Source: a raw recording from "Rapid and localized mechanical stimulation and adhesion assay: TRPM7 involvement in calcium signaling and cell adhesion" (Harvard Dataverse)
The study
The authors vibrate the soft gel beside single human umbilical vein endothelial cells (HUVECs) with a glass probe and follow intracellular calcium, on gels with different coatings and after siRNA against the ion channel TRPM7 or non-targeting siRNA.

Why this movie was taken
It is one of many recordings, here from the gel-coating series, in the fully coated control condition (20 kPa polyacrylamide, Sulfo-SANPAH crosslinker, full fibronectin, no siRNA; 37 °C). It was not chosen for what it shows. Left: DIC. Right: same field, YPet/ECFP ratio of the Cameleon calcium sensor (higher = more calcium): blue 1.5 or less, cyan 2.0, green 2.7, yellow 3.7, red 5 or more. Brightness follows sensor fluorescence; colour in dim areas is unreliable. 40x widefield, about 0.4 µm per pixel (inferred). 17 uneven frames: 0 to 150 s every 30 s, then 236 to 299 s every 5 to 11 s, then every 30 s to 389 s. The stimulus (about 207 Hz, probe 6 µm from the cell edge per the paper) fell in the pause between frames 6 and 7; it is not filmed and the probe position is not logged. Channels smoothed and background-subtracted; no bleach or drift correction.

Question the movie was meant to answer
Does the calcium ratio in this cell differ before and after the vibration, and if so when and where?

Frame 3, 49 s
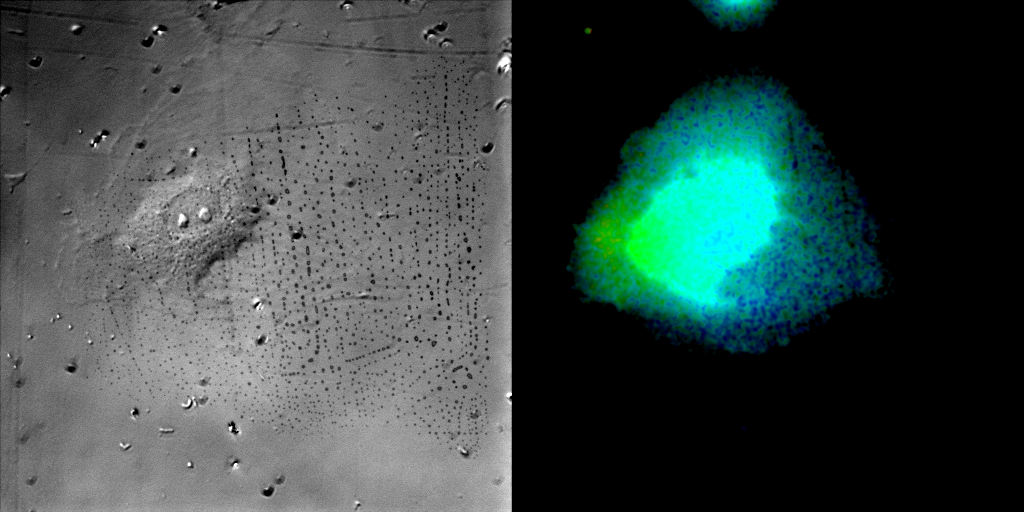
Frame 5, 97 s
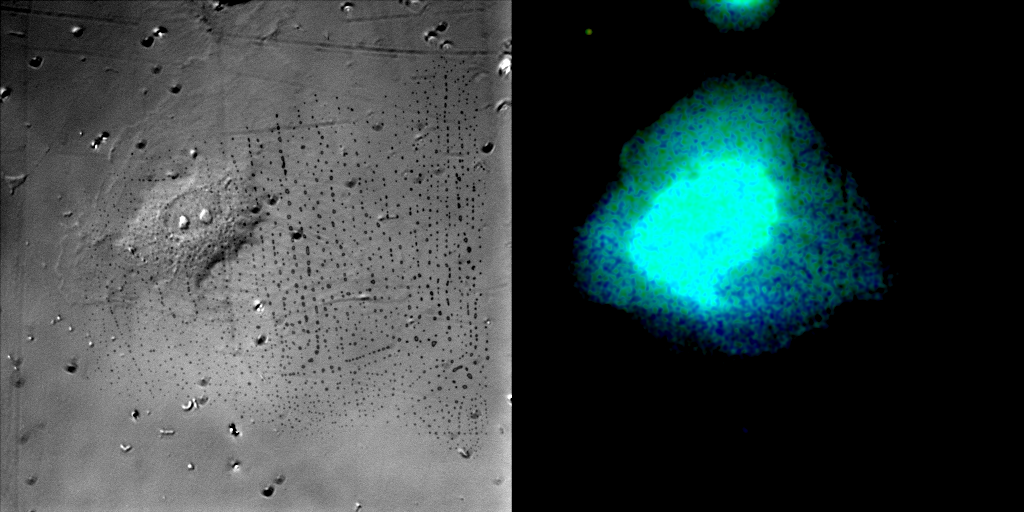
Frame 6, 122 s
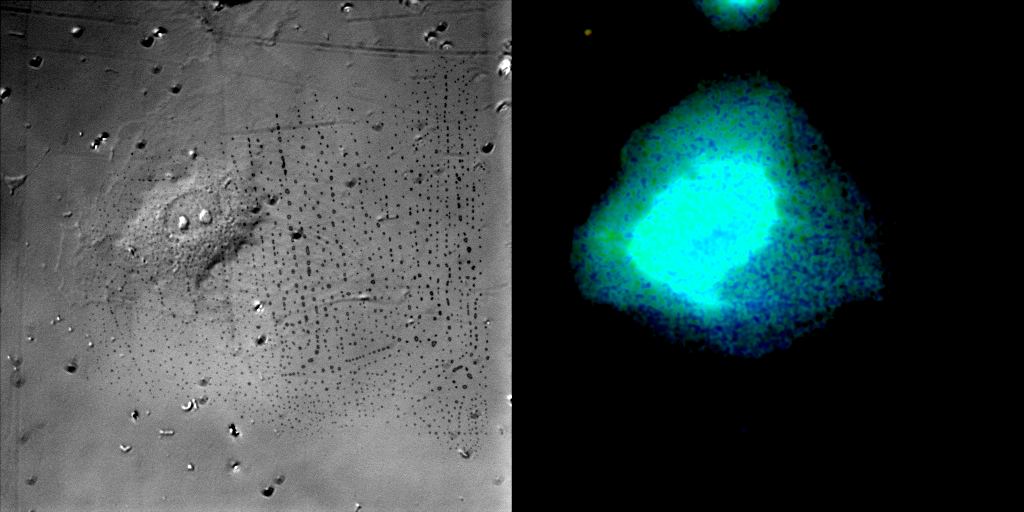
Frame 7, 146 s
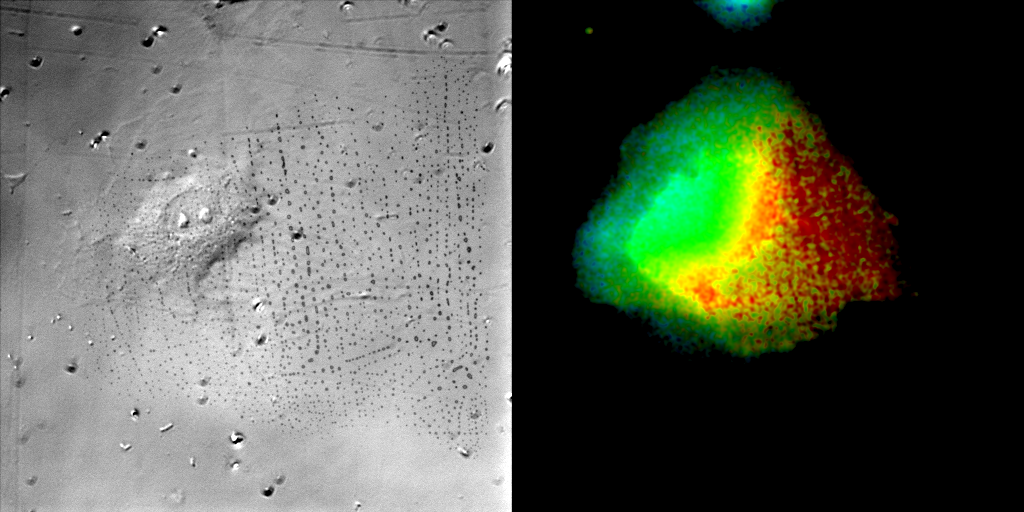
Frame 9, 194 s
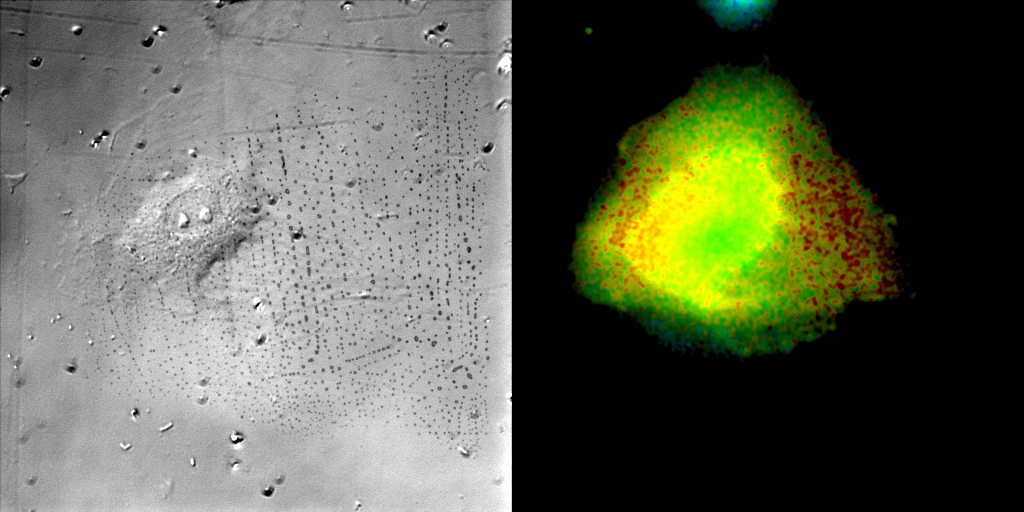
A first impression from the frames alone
The flank that fires spontaneously before the stimulus becomes the late peak of the large wave arriving from the opposite side. Seen: this flank rises alone at frame 3 (about 2.5, peak near 2.9). It is weakly raised again in a thin-margin patch at frame 6 and is only slightly raised at frame 7, while the broad lamella is already very high. By frame 8 it exceeds mid-body (about 4.3 against 3.6 to 3.9). Known: a passively diffusing signal should weaken with distance, whereas calcium-primed IP3 receptors can regenerate it. Inference: the cell may carry a fixed excitable domain that both fires spontaneously and amplifies a distant trigger, so the response map after vibration would partly show pre-existing excitability rather than where force was applied. Thickness, sensor saturation in the lamella, or a mid-body already past its peak could also contribute.

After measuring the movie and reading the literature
Hot edge of a cell and calcium wave
One edge of a blood-vessel cell gave small calcium flashes of its own before being shaken, and its side was among the brightest when a later wave arrived, but nearby parts that had been almost quiet became nearly as bright, and only one of three other flashing cells behaved in a similar way.

The tests that would settle this could not be run: no images exist during vibration, the probe side is unlogged, and nothing was blocked. The cross-cell test that could be run mostly went against the claim: of three other cells with spontaneous events, one had its active site become a late distant peak.

The cell has a small active spot on its left edge. At 60 s calcium there reaches 1.44 times baseline and fades into the neighbouring body, while most of the cell stays flat. At 150 s the same spot reaches 1.12 times baseline, outside the range of comparison discs. Both precede the stimulus.

When imaging resumes the right lamella is already high and the left body reads 2.56. Five seconds later the left body reads 4.34, above mid-body and level with the lamella median. The first reader's sequence is there.

Does the spot explain the late peak? Loosely at best. The left-half maximum lies about 20 um away in thicker cytoplasm, and the spot itself rises less. High calcium forms an arc over the far rim: sectors that barely moved at frame 3 reach 2.05 times baseline, the hottest sector 2.10, first of twelve. Once geometry and frame 7 level are known, frame 3 adds one to two points of explained variance, always with a positive sign. Active body pixels beat inactive ones at matched frame 7 level, but that sets rim against core. A single widefield plane and 5 s sampling could themselves produce part of the low core.

Other cells are mixed. In 04-30 C6 a faintly pre-active pole fired about 20 s after imaging resumed while the middle was flat: a second event, not a travelling wave. In 04-20 C2 a very active pole produced nothing in the sampled frames. In FN C1 the most active end stayed quiet during the response and fired about two minutes later, although its other end, also raised beforehand, did respond.

The nearest paper opened, PMC5157078, found that 36% of spontaneous area in mesenteric arteries overlapped flow-evoked wave origins and that most evoked waves began elsewhere. Repeated firing from one endothelial location is also known (PMC6341391), and global vibration responses need PLC and ER calcium (PMC3203865). The source passages searched do not discuss spontaneous sites.

Seen: a recurring edge spot and a wave that peaks high on the same side. Untested: any causal link, and its mechanism. The likeliest reading is that an active edge and a regenerative wave share a side; a relay keeps about 15%, for this cell only.

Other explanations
Excitable domain amplifies the arriving wave: about 15%. For: same side, body rho 0.80, top-ranked rim sector, positive coefficients. Against: 1-2 points of R2; spot below adjacent body; similar in only 1 of 3 other cells.
Independent second event at the left site, during or just after the pause, merging with the wave: about 12%. For: 04-30 C6 shows such an event; the spot is 1.16x at frame 7. Against: nearby far regions are similar then (1.12-1.19x), and the front looks continuous.
Artefact or optics: about 8%. One widefield plane averages depth, so nucleus or thickness could lower the core; body brightness is clipped, so thickness could not be corrected; 5 s sampling and the unfilmed pause can shift apparent peaks; lamella display is partly clipped. Smoothing and colour coding do not readily make the frame 3 event: DIC is still, the flank is unclipped and the ratio returns to baseline. The trough lies to the lower right of the nucleoli and does not clearly match the nucleus.

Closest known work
Nearest: PMC5157078 (opened by keyword). In rat arteries it compared spontaneous sites with flow-evoked wave origins: 36.0 +/- 6.5% of spontaneous area overlapped origins in mesenteric artery, 13.95 +/- 2.2% of origin area overlapped spontaneous sites, and most evoked waves began elsewhere. Same: whether spontaneous sites predict the evoked map. Differs: flow, and origins rather than amplitude at the far end of a wave.
PMC6341391 (opened by keyword): single endothelial locations give repeated spontaneous events of varying size, including partial waves. Same as frames 3 and 6; no vibration.
PMC3203865 (opened by keyword): same lab, vibrated HUVECs, 80% global and 20% local responses; global ones need PLC and ER calcium.
PMC8302619, PMC5702060 (opened by keyword): puffs recur at immobile IP3-receptor sites in cultured cells, at far smaller scale.
PMC4655115 (opened by keyword): review citing endothelial calcium waves starting at caveolae; the primary papers were not opened.
Left as new: only the untested possibility that a spontaneous edge site raises the far end of a vibration-evoked wave.

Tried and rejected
- NOT RUN, not possible here: imaging through the pause, moving the probe, IP3-receptor or ER block, sensor calibration, thickness correction.
- NOT RUN, possible in principle: a rotation or spatial null for the overlap, and the remaining movies.
- Whole-cell frame 3-8 correlation 0.01: no support. Body-only 0.80: supports, but confounded rim v core.
- Matching on frame 7: supports, same confound.
- Regression: tiny gain, positive coefficients; quadratic position terms can absorb a real hot spot, so neither proof nor disproof.
- Pre/post rank correlations in other cells, 0.18-0.57: highest in the non-responding cell, so discarded.
- Frame 16 spot rise 1.052x: within other discs (mean 1.036, maximum 1.099), rejected.
- Drift and flank clipping: excluded.

